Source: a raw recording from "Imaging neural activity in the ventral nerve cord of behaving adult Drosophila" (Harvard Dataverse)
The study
The authors open the dorsal thorax of adult flies, removing flight muscle and part of the gut, to image the ventral nerve cord (VNC) by two-photon microscopy while the tethered fly moves its legs on an air-supported ball.

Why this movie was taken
It is one of the pan-neuronal recordings (GMR57C10-Gal4), made to observe activity across VNC populations during behaviour and used for image registration. Left: one horizontal section, 0.47 µm/px, orientation unrecorded; cyan GCaMP6s (calcium), red tdTomato (activity-independent), white both. Cyan rising relative to red reports calcium; changes shared by both suggest tissue motion, which is uncorrected. Right: simultaneous infrared side view, scale unknown; yellow is a computed tint marking pixels that moved during that frame. 250 frames, 0.992 s apart, 0-246.9 s; images smoothed, fixed contrast per channel. With one camera snapshot per frame, steps and walking direction are not resolved. Behaviour is spontaneous apart from air puffs at 111.0, 114.6 and 192.1 s. There is no control group, and the trial was not chosen for its content.

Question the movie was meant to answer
Does GCaMP6s signal in the nerve cord change relative to tdTomato when the fly moves or is puffed, and if so, where and when?

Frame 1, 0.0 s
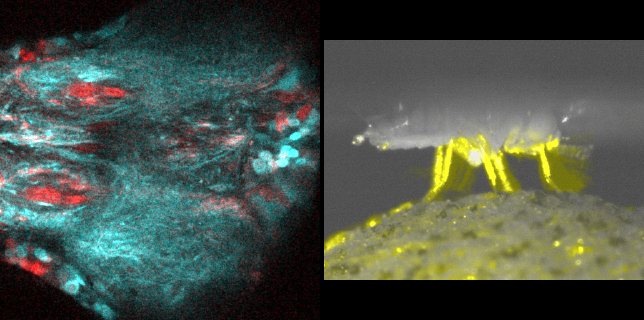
The ventral nerve cord is the fly's counterpart of a spinal cord. Descending axons from the brain and sensory axons from the legs converge on local interneurons and motor neurons, whose output drives the leg muscles. In insects the cell bodies sit in an outer rind and synapses fill the inner neuropil. Here rounded somata line the edges of the section, and fibrous neuropil lies on both sides of a darker, probably midline, zone with lengthwise tracts. Nearly all neurons should carry GCaMP6s, which brightens when spikes and synaptic input let calcium in, and tdTomato, which does not respond to activity. The recording asks whether calcium rises relative to tdTomato when the fly moves or feels an air puff, both of which should engage leg circuits.

The fly is already active: its legs and the ball surface are tagged as moving, so this is not a resting baseline. GCaMP6s outweighs tdTomato through most of the neuropil, most strongly in a lateral patch on one side, perhaps a leg neuropil, while a few compact tdTomato-rich profiles, possibly axon bundles, show little GCaMP6s. One frame cannot separate high calcium from uneven expression or a tilted section; a later still period will provide the comparison.

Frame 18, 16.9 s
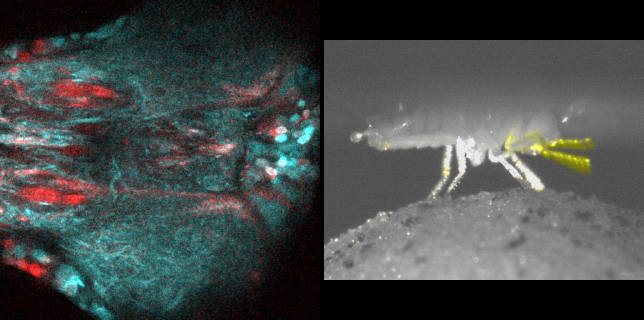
The leg motor system stops and restarts during this interval, and neuropil calcium follows with a lag. The fly moves with the ball, halts at about 5-6 s, and is stepping again by 6.9 s. GCaMP6s in both lateral neuropils falls through the halt and is lowest at 6.9 s, when the legs have just restarted; it is already recovering at 7.9 s and strong again by 9-11 s, while tdTomato changes much less. Slow indicator kinetics could explain that lag, since calcium signals build up over several steps. A further halt lasting about one frame, at 12.9 s, leaves no clear dip, as expected if the signal outlasts short gaps in movement.

By 15-17 s the fly has switched behaviour: the ball is still, four legs stay planted, and one end pair, probably the forelegs, is lifted and moving, which suggests grooming. Local circuits for that pair must be active while the others mostly hold posture. Consistent with reduced overall drive, GCaMP6s has dimmed across the neuropil, including the initial bright lateral patch, so uneven expression alone does not explain that patch.

Somata at one end rearranged between 10.9 and 13.9 s, meaning the section shifted; the 13.9 to 16.9 s fall, in a similar plane, is safer evidence.

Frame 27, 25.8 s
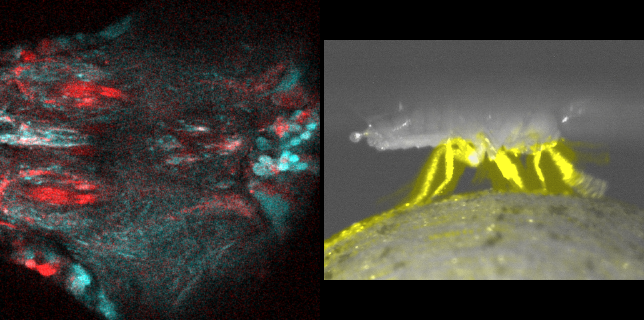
The neuropil winds down as the fly comes to rest, providing the quiet comparison missing at the start. The probable forelegs are still sweeping through the air at 17.8 s, then lower and are nearly still by 19.8-21.8 s. GCaMP6s falls across both lateral neuropils, slowly while those legs sweep and faster once they settle, and the tdTomato-rich bundles stay bright in a similar plane. Calcium is therefore probably dropping, through less synaptic and spiking activity plus slow clearance of calcium and indicator signal. The level at 16.9 s was not yet baseline: it may have included foreleg drive, leftover calcium from walking, or both, and the slower fall during sweeping suggests that foreleg drive contributed.

A brief movement of the same legs at 22.8 s brings no obvious rebound. By 25.8 s all visible legs and the ball are moving, yet the neuropil remains dim, repeating the lag seen at 6.9 s. The legs were still at 24.8 s, so movement is at most about a second old and calcium has not had time to build. The end somata stay GCaMP6s-bright, dimming only slightly, and the midline tracts hold nearly steady in both channels.

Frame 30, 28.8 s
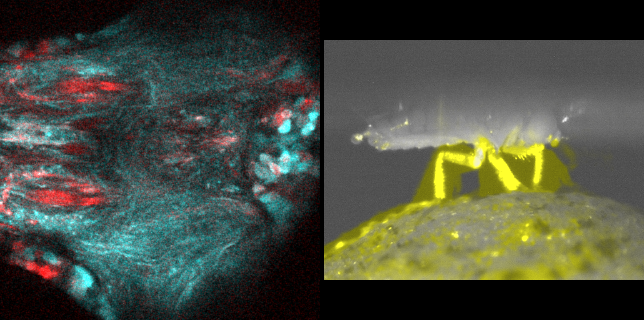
Walking-like leg activity is now sustained, and calcium builds across the leg circuits. The legs change posture from frame to frame and the ball surface keeps moving. GCaMP6s rises slightly at 26.8 s and clearly at 27.8 s in both lateral neuropils, more on the side that was brightest at the start. tdTomato changes little up to then and the plane looks similar, so a calcium rise is the best explanation. The 28.8 s frame is brighter still, but the end somata have rearranged, so part of that last step may come from a section shift.

This supports the earlier reading that the dim neuropil at 25.8 s was caught before calcium had built up. Repeated synaptic input and spiking probably sum faster than GCaMP6s decays. Motor commands, local rhythms and leg sensory feedback could all contribute; pan-neuronal labelling cannot separate them. The compact bundles remain tdTomato-dominated, perhaps because calcium changes less in axon tracts than in synaptic neuropil.

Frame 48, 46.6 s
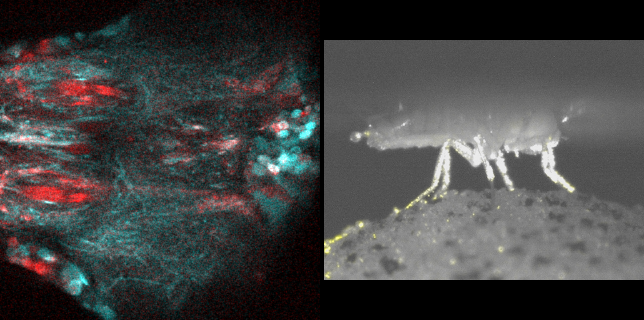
The leg circuits stay active while the fly walks, then quieten when it stands. Leg and ball motion is present in the sampled frames through 40.7 s, and GCaMP6s stays high in both lateral neuropils without climbing steadily, probably because calcium entry roughly balances clearance. The section shifts during walking, bringing tdTomato-rich tracts in and out of view, so smaller regional differences are unreliable.

By 43.6 s the legs are planted and the ball is still, yet neuropil GCaMP6s has fallen only modestly; by 46.6 s it is clearly dim. The same branching fibre and tdTomato-rich tract are visible in both frames, and the bundles keep their tdTomato, so this is probably a real calcium fall. Residual calcium and slow indicator decay can explain the delay after stopping, mirroring the lag at onset. Standing still needs some motor output, so dim does not mean silent. Many end somata remain GCaMP6s-bright, perhaps from strong expression or high resting calcium; insect somata often follow synaptic activity weakly.

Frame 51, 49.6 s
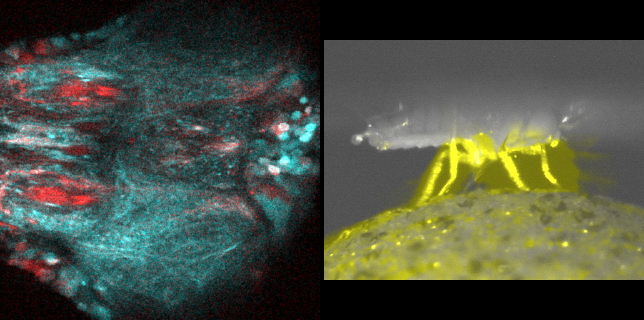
The fly resumes walking-like movement without a puff, and calcium builds again in the leg circuits. The legs are planted at 46.6 s; by 47.6 s legs and ball are moving, and they continue through changing postures. GCaMP6s rises only slightly at first, is clearly higher in both lateral neuropils at 48.6 s, and higher still at 49.6 s. The paired tdTomato-rich bundles stay similar, so calcium entry, rather than a gain in both channels, best explains the rise.

This onset starts from clear standing quiet and repeats the one- to two-second build-up seen after 25.8 s, supporting slow summation of repeated synaptic input and spiking. The side that was brightest earlier again brightens most, while the midline zone changes less. Tilt or uneven expression could exaggerate that asymmetry. Fine fibres and edge somata change with small section shifts, so the broad neuropil rise is safer evidence than any single process.

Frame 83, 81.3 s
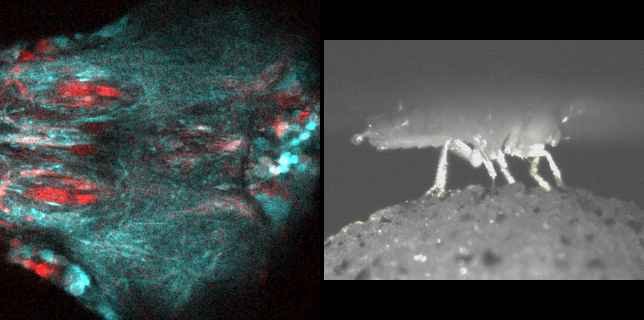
Calcium in the leg circuits follows a run of stops and restarts with a lag of a second or two, so the level does not simply track whether the legs are moving at that instant. The fly stands still at 52.6-53.6 s, and GCaMP6s falls on both sides while the paired bundles keep their tdTomato, suggesting a real calcium fall. At 54.5 s the legs have only just restarted, so both lateral neuropils are still at their low point. Calcium then climbs until about 57.5 s, falls again when the fly halts at 58.5-59.5 s, and is barely recovering at 60.5 s, in the first second of renewed stepping.

A longer walking-like bout from 60.5 s brings GCaMP6s to a strong plateau at about 63-80 s, consistent with summed activity; a halt of about a second at 74.4 s, with only the probable forelegs moving, costs it little. At 65.4 s long tdTomato-rich tracts enter view on both sides together, probably a shift in depth, so that frame's intensity is less certain.

The legs stop at 81.3 s and both lateral neuropils have begun to dim, though they remain well above their 54.5 s level. With movement only just over, leftover calcium explains this most simply.

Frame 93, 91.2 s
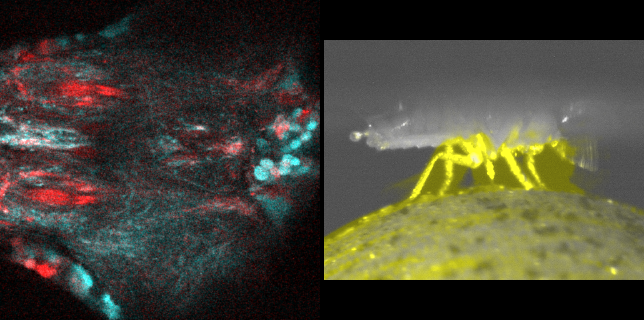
Calcium in the leg circuits decays over a long stand, then starts to rise as spontaneous movement returns, well before the first puff. From 81.3 to 90.2 s the legs stay planted in nearly the same posture, while GCaMP6s falls by about 60% in both lateral neuropils, with a time constant near 3 s, mostly before 86.3 s. The paired bundles keep their tdTomato and the main fibres remain recognisable, so tissue shift cannot explain most of the fall. Because posture hardly changed, much of the 81.3 s signal was probably leftover calcium and indicator signal from earlier activity, or firing that wound down slowly, rather than steady postural drive.

The midline tracts and the end somata lose only about 15% of their GCaMP6s, so the decline is strongest in the lateral neuropil, where leg-related synapses probably lie. A large edge soma beside the brighter neuropil also dims, but more slowly, over many seconds.

By 91.2 s legs and ball are moving strongly, but only the previously brighter side has recovered slightly, as expected if movement began within the last second and calcium is still building. That side may appear first simply because its lines are scanned later within the frame.

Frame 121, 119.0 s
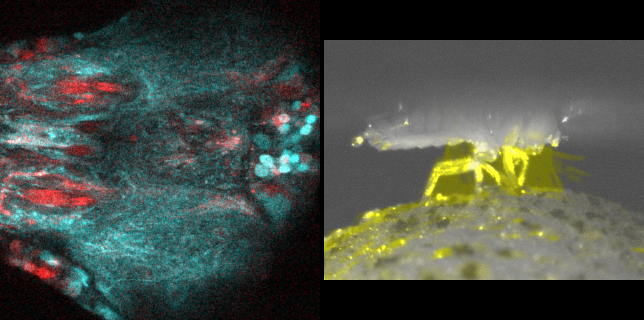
The leg circuits fire a short spontaneous bout, settle into their deepest quiet so far, then become strongly active right after the second air puff. Movement from 91.2 s lasts only about three seconds, and lateral-neuropil GCaMP6s rises roughly twofold to a peak at 93.2 s before the legs stop at 94.2 s. The fly then stands in almost one posture for about 20 s. Neuropil calcium decays with a time constant near 3 s, mostly by 101 s, then stays flat, probably a standing baseline; the large edge soma dims more slowly and is still falling at 114 s.

The first puff, at 111.0 s, moves no leg and changes neither lateral neuropil in any frame through 114 s. A puff that does not evoke movement therefore produces no detectable neuropil calcium here, although a weak or very local response could be missed.

After the second puff, at 114.6 s, faint movement is tagged in all legs by 115.1 s, stepping starts at 116.1 s, and calcium first rises in that frame, reaching high levels on both sides by 119.0 s and less medially. The paired bundles, fine curved fibre and end somata remain recognisable, so calcium entry best explains the rise. After so long a stand, the puff probably triggered this bout, through sensory and descending drive, with movement-related activity and feedback then contributing.

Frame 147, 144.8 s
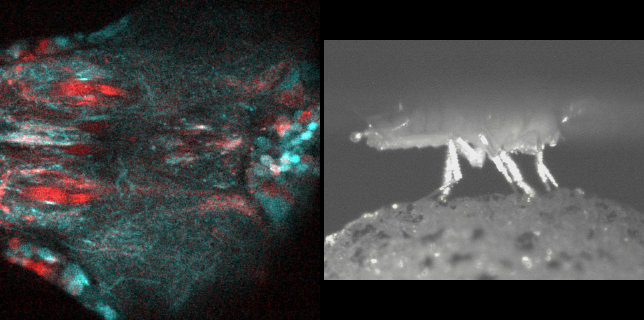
The leg circuits stay strongly active through a long, briefly interrupted walking-like bout, then quieten as the fly passes through probable foreleg grooming into standing. At 120-122 s the ball stops and only some legs move, with small motions; GCaMP6s in the brighter lateral neuropil sags slightly, then recovers as stepping resumes at 123 s. It stays high through about 139 s, even at 127.9 s when ball motion is weaker. Activity so long after the puff is hard to credit to the stimulus alone; locomotor drive and leg feedback probably sustain it.

At 140.8-142.8 s the ball is nearly still, the probable forelegs are raised and moving, and the other legs are planted. GCaMP6s falls there, but more slowly than once every leg is still, which suggests that foreleg drive adds to the leftover walking signal. By 143.8 s the forelegs are down, and by 144.8 s both lateral neuropils are dim.

tdTomato-rich tracts appear on one side, then the other, as the section shifts. The paired bundles nevertheless keep their tdTomato, so the broad final dimming is probably a real calcium fall.

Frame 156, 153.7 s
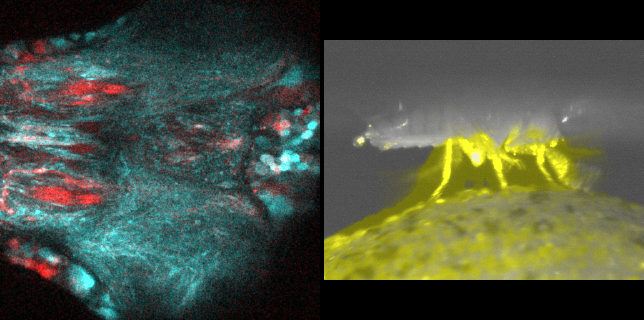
The leg circuits reach a quiet standing state and then switch back on spontaneously, about 35 s after the last puff. The legs stay planted through 148.7 s while GCaMP6s in both lateral neuropils loses roughly another 30%, so the 144.8 s level still included a good deal of decaying signal. Movement starts at 149.7 s, and by 150.7 s calcium has begun to rise on both sides; it is higher at 152.7 s and strong by 153.7 s, again consistent with summation over repeated activity. The previously brighter side shows the rise about a frame earlier, but it is also the side scanned later within each frame, so this need not mean that its circuits start first.

At 152.7 s tdTomato-rich tracts appear on both sides and the end somata rearrange, so a depth shift makes that step uncertain. By 153.7 s the tracts have gone and the somata largely match their standing arrangement, making a real calcium rise the best explanation. One large edge soma beside the brighter neuropil also gains GCaMP6s, possibly from activity in that neuron, though a slight shift could contribute.

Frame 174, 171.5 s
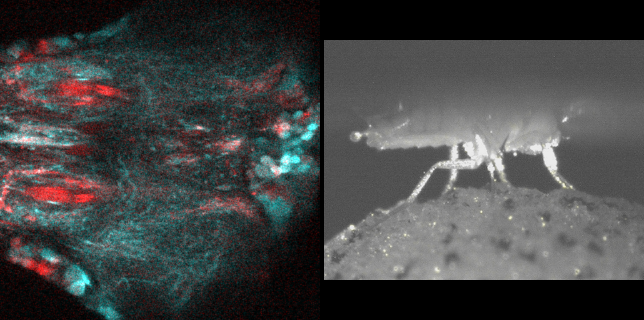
The leg circuits hold high calcium through about 15 s of continued leg activity, then fall quickly once the fly stands. Legs and ball move in the frames through 159.6 s, and lateral-neuropil GCaMP6s stays on a plateau, as in earlier bouts. At 162.6 s the probable forelegs are lifted and drawn together while the other legs keep moving and ball motion weakens, suggesting a grooming-like movement mixed with stepping. Calcium remains high there and at 165.6-168.6 s, when legs are still moving, so it probably reflects foreleg drive, stepping or adjustment, and accumulated walking signal together.

The legs stop at 169.5 s and stay planted. By 171.5 s both lateral neuropils have dimmed by about 40%, in step with each other, although the brighter side still looks brighter. The paired bundles keep their tdTomato and the end somata resemble those at 168.6 s, so this is probably a real calcium fall.

Long tdTomato-rich tracts enter on both sides at 162.6 s and again in some later frames, making those intensities less certain. The large edge soma's outline changes with these shifts, so its level during movement is unreliable; once the legs stop and its outline is back, it is still GCaMP6s-bright, which suggests that calcium rose in that neuron during the bout.

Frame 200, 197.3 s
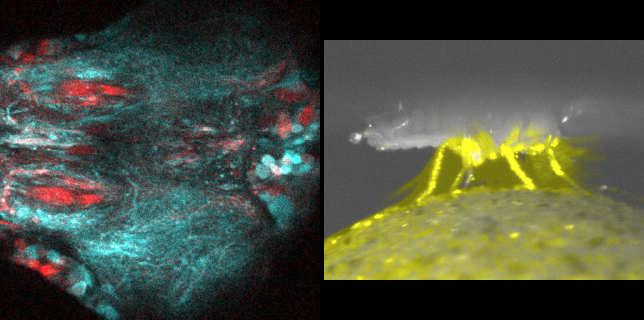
The leg circuits decay to a standing baseline, then switch on at the third puff at 192.1 s, the second puff-linked start. The legs stay planted through 190.4 s, over 20 s in all, while lateral-neuropil GCaMP6s falls mainly by 180.5 s and then stays flat; the two sides decay in proportion, so the 171.5 s signal was largely leftover. The large edge soma dims more slowly and is still falling after 180 s.

The first faint foreleg and ball movement falls in the frame that spans the puff, stepping follows within a second, and calcium begins to rise at 192.4 s. It climbs on both sides to a strong level at 197.3 s with movement continuing. The paired bundles and curved fibre persist, so calcium entry best explains the broad rise, although rearranged end somata indicate some section shift.

The puff probably triggered movement through sensory and descending pathways, with motor drive and leg feedback then sustaining calcium. The rise is no faster than in spontaneous bouts such as that at 91.2 s, so no separate puff component shows. A coincidental start cannot be strictly excluded within one frame, and the first puff's lack of effect shows that responses vary.

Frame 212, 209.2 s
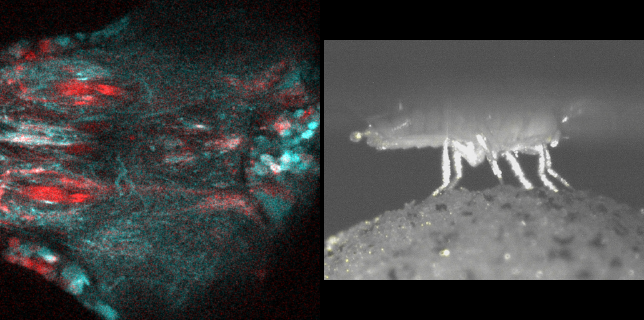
The leg circuits stay active for at least 11 s after the third puff, then quieten as the fly passes from walking-like movement through a brief movement of the probable forelegs into standing. Legs and ball move through 203.3 s with lateral-neuropil GCaMP6s still high, so ongoing motor drive and leg feedback probably outlast the puff itself. At 205.3 s the ball has almost stopped and the probable forelegs are extended off it and moving, perhaps grooming or repositioning; calcium is intermediate, again mixing foreleg drive with leftover walking signal.

By 207.2 s the legs are planted and nearly still, and GCaMP6s keeps falling in both lateral neuropils to 209.2 s. The plane is similar in those two frames and the bundles keep their tdTomato, so this last fall is probably real calcium clearance.

Long tdTomato-rich tracts come and go from 199.3 to 205.3 s, then fade at rest, probably because leg or body movements push the cord in depth; intensities during the bout are therefore less certain.

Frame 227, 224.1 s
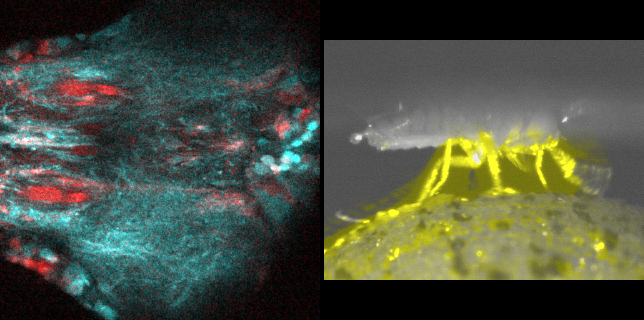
The leg circuits produce a brief, weak bout, return to quiet, then switch on strongly, all without a puff. Legs and ball start moving at 211.2 s and keep moving at 212.2 s, and GCaMP6s rises only modestly in the lateral neuropils. From 213.2 to 215.2 s the ball is still and the probable forelegs are held forward and moving, perhaps grooming. Calcium does not decay over those three seconds but holds level on both sides, then falls as soon as the forelegs stop at 216.2 s, reaching a dim level by 219.1 s. Foreleg activity alone therefore probably keeps some calcium entering these neuropils, rather than the level being only leftover walking signal.

Movement resumes faintly at 220.1 s and fully at 221.1 s. By 222.1 s calcium is up on both sides, further on the previously brighter side, and both are strong by 224.1 s. The paired bundles and edge somata remain recognisable, supporting real calcium entry. The contrast between bouts fits summation, since the first included only about two seconds of stepping.

A long tdTomato-rich tract is strongest at 211.2 s, while all legs step, and persists more weakly while the forelegs are up. Leg movement in general, rather than foreleg lifting alone, probably displaces the cord.

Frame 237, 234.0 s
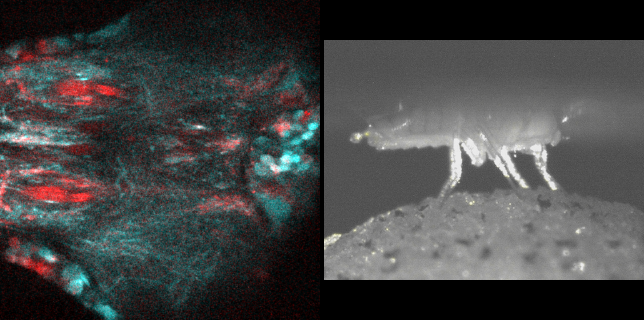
The leg circuits stay strongly active until the fly stops walking, then quieten within about five seconds as it passes through a brief movement of the probable forelegs into standing. Legs and ball move through 229.1 s with GCaMP6s high in both lateral neuropils. At 231.0 s the ball is still and only the probable forelegs move; calcium is somewhat lower, though a depth shift makes that step uncertain. The forelegs are down and almost still by 232.0 s, and GCaMP6s falls clearly by 234.0 s on both sides, while the bundles keep their tdTomato and the end somata look similar. This is probably real clearance of calcium after synaptic drive and spiking subside, with slow indicator decay stretching it past the last steps.

Long tdTomato-rich tracts appear at 231.0 s with the forelegs up and vanish once they lower, supporting cord displacement. One also appears during walking at 227.1 s, however, so foreleg lifting is not the only cause.

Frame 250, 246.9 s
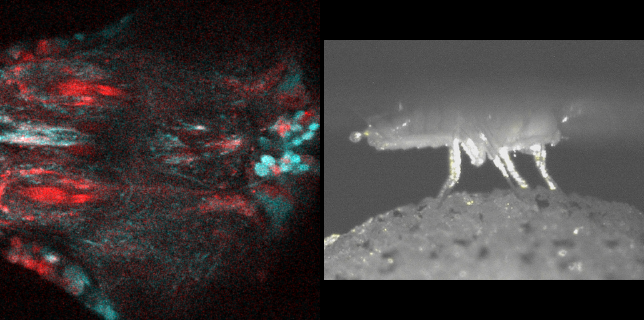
The leg circuits relax to a standing baseline as the recording ends, with calcium clearing for several seconds after the legs have settled. The fly keeps nearly one posture throughout; faint motion tags on the legs and ball bring no step and no calcium rise. GCaMP6s falls in both lateral neuropils in proportion, with a time constant near 3 s, mostly by 238-240 s, then levels off, while the paired bundles and fine fibres persist with similar tdTomato. This repeats the earlier decays and fits fading synaptic drive plus slow indicator kinetics.

The midline tracts lose only about a tenth of their GCaMP6s, so the fall is again mainly lateral. The large edge soma roughly halves while keeping its outline and most of its tdTomato, and it is still falling after the neuropil has levelled. Calcium in that cell therefore probably changes too, and clears more slowly than in the neuropil, as might be expected of a large cell body; slightly rearranged end somata show only a small shift.

Across the trial, lateral-neuropil calcium rises with movement, with or without puffs, and the one puff that moved no leg left it flat. Two puffs probably triggered movement, but nothing shows a calcium response to the air itself.

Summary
Leg premotor circuits in the fly's ventral nerve cord combine descending commands with leg sensory feedback to drive motor neurons. GCaMP6s slowly sums the resulting calcium entry. In this trial, both lateral neuropils, probably leg neuropils, switched between low calcium during standing and nearly fourfold higher signal during walking-like movement. Calcium was high at 0 s, fell after walking and probable foreleg grooming (16.9-21.8 s), and rebuilt from about 26 s. It dipped at each halt (46.6, 53.6 and 59.5 s), stayed high to 80 s, and decayed over long stands, deepest by 105-114 s, with one short bout peaking at 93 s. Strong bouts followed from 116 s to about 139 s, from 150 s to about 169 s, and from 192 s to about 204 s. A weak bout at 211-215 s preceded a strong one from 221 to 230 s, then calcium relaxed to baseline by 246.9 s. Rises began within about a second of movement and took several seconds to plateau; falls had a time constant near 3 s, so calcium followed recent activity rather than instantaneous posture. tdTomato-rich bundles changed far less.

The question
For movement, yes: GCaMP6s rises relative to tdTomato in both lateral neuropils, about 3.8-fold on each side, against about 2-fold medially, 1.3-fold in the midline tracts and 1.4-fold for tdTomato in the same neuropil. The best evidence is 46.6 to 49.6 s and 149.7 to 153.7 s for onset, and 81.3 to 90.2 s and 234.0 to 246.9 s for decay with legs planted. For puffs, the answer depends on whether the fly moves. The first (111.0 s) moved no leg and left calcium flat. The second (114.6 s) and third (192.1 s) each ended a stand of about 20 s: legs moved within about a second and calcium rose within about two, so both probably triggered walking. Those rises were no faster than spontaneous ones, so no response to the air itself, apart from movement, is seen. Three puffs are few, plane shifts limit finer localisation, and nothing here separates motor drive from sensory feedback.

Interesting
1. One lateral neuropil always looked brighter and seemed to rise first (91.2, 150.7, 222.1 s), but this probably does not reflect stronger or earlier drive. The ratio between the sides is much the same at rest and during bouts, about 2.4-2.8, as expected from tilt or expression. The apparent lead, about half a frame, fits later scanning of that side, and another fly recorded the same way shows the same order. Confidence is fairly high. Test by reversing the scan direction, with volumetric imaging and tracking of both sides' legs.

2. Midline tracts and many end somata kept most of their GCaMP6s while lateral neuropil dimmed (89.2, 246.9 s), but one large edge soma did fall, with a time constant of about 7-13 s. The steady signal could mean tonic descending or ascending activity, or merely strong expression and high resting calcium; the slow soma suggests delayed calcium clearance or firing that winds down slowly. The patterns are fairly sure, the causes are guesses. Test by silencing activity, or with sparse drivers and a voltage indicator.

3. When only the probable forelegs moved, calcium fell about 10% per second above baseline, against about 27% when every leg was still, and at 213-215 s it held level until the forelegs stopped. Grooming-like movement therefore probably drives part of these circuits, although the short foreleg movement at 22.8 s gave no rise and cord displacement could contribute. Confidence is moderate. Test by evoking foreleg grooming from long rest, with faster indicators, motion correction and leg tracking.

